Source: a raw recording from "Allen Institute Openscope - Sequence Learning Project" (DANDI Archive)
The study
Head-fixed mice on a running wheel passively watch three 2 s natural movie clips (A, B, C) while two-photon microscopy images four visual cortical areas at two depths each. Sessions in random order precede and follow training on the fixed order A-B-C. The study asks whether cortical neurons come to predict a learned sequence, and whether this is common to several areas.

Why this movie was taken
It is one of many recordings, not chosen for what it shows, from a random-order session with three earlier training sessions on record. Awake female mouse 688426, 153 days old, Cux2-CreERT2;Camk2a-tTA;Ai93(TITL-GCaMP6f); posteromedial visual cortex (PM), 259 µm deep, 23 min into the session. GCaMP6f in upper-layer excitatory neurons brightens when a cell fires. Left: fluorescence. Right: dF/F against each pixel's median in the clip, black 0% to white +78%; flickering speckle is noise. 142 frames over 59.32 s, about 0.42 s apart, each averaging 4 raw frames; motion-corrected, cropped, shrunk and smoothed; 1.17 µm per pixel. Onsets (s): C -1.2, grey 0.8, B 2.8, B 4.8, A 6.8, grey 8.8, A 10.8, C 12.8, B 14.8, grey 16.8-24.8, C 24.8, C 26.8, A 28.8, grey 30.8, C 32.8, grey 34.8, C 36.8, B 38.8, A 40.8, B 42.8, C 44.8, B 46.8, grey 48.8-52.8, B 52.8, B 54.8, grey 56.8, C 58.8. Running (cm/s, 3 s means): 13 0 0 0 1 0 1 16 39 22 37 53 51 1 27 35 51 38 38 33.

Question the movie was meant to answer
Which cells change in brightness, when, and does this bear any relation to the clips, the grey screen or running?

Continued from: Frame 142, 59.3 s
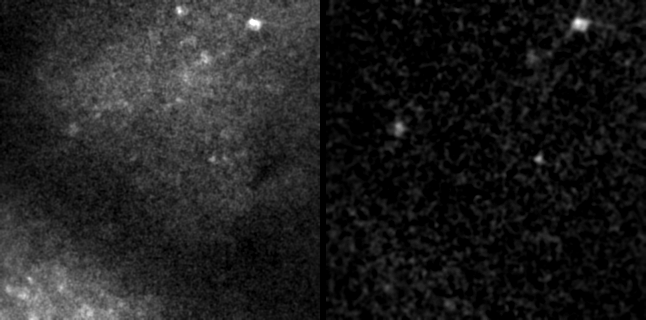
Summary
Upper-layer PM excitatory neurons fire in sparse, brief bursts. Spikes admit calcium, GCaMP6f brightens, and most signals clear within about a second; signals lasting longer suggest continued spiking. Individual cells took turns throughout, with clips, in grey, at rest and while running. A far-side neuron fired in each of the first three B's (4.2, 5.9, 16.4–18.5 s). An upper-margin neuron burst repeatedly for seconds: from late B through A into grey (6.3–10 s), again in A (11.4 s), in grey (22.3 s) and from late C through grey (34.5–37.0 s). A corner dendrite fired around 12.6 s and again at 16.0 s. A loosely synchronous group joined late in B at 16.4 s, turned over by 16.8 s and collapsed in grey, leaving PM almost silent at 19.8 s. From then on activity stayed sparse, through grey and fast running.

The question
The movie shows clearly which cells fire and when, but no reliable link to any clip. Of about 100 active sites, none repeated its time course with clip identity better than shuffled labels (p < 0.05), whereas the same test on two V1 recordings from other mice found 21% and 72% of sites. The best candidate, the far-side neuron, fired strongly only from B, in three of eight B's: the first three, at rest, and none afterwards. Among so many sites such a pattern could be chance. One of the upper-margin pair also fired in three B's (16.0, 42.9, 47.5 s), at differing delays, and then in C at 59.3 s. The two dark-band cells seen in the first two C's were different neurons, and no dark-band cell repeated with C. Grey does not stop firing: strong bursts began there at 20.6–21.5, 22.3 and 50.5 s. Running neither was required (16.0–16.8 s, about 0 cm/s) nor recruited the population (33–36 s, 53 cm/s); the number of active sites did not follow speed (rank correlation 0.06 over twenty 3 s means). Effects on single cells remain possible. Random order and few repeats leave sequence prediction untested.

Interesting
1. About 15 sites were active together at 16.4–16.8 s, against one to four at most times, while the mouse was still, and they peaked and faded at different times. None of the other seven B's exceeded five. This could be shared drive that appeared only once or, more probably, a spontaneous population event. I am confident of the activity, unsure of its cause. Many B repeats with pupil and face video would separate these.

2. The corner dendrite's trunk and fine branches brightened together at 13.0 and 16.0 s, and the branches dimmed first; fine processes also lit up around two strongly bursting upper-margin somata (34.9, 43.3 s). Back-propagating or dendritic spikes could do this, with faster clearance in thin processes. I am confident these are dendrites, not of the mechanism; clipping of the trunk and focus shifts could contribute. Faster imaging of soma and dendrite together would test order.

3. Some neurons stayed bright for seconds across stimulus changes (6.3–9.7, 34.9–36.6, 42.9–45.4 s). Neither clip identity nor speed explains this well, so prolonged spike trains or persistent network activity are likely. I am moderately sure, because clipping hides peaks. Unclipped traces with spike inference, or targeted electrophysiology, would tell.

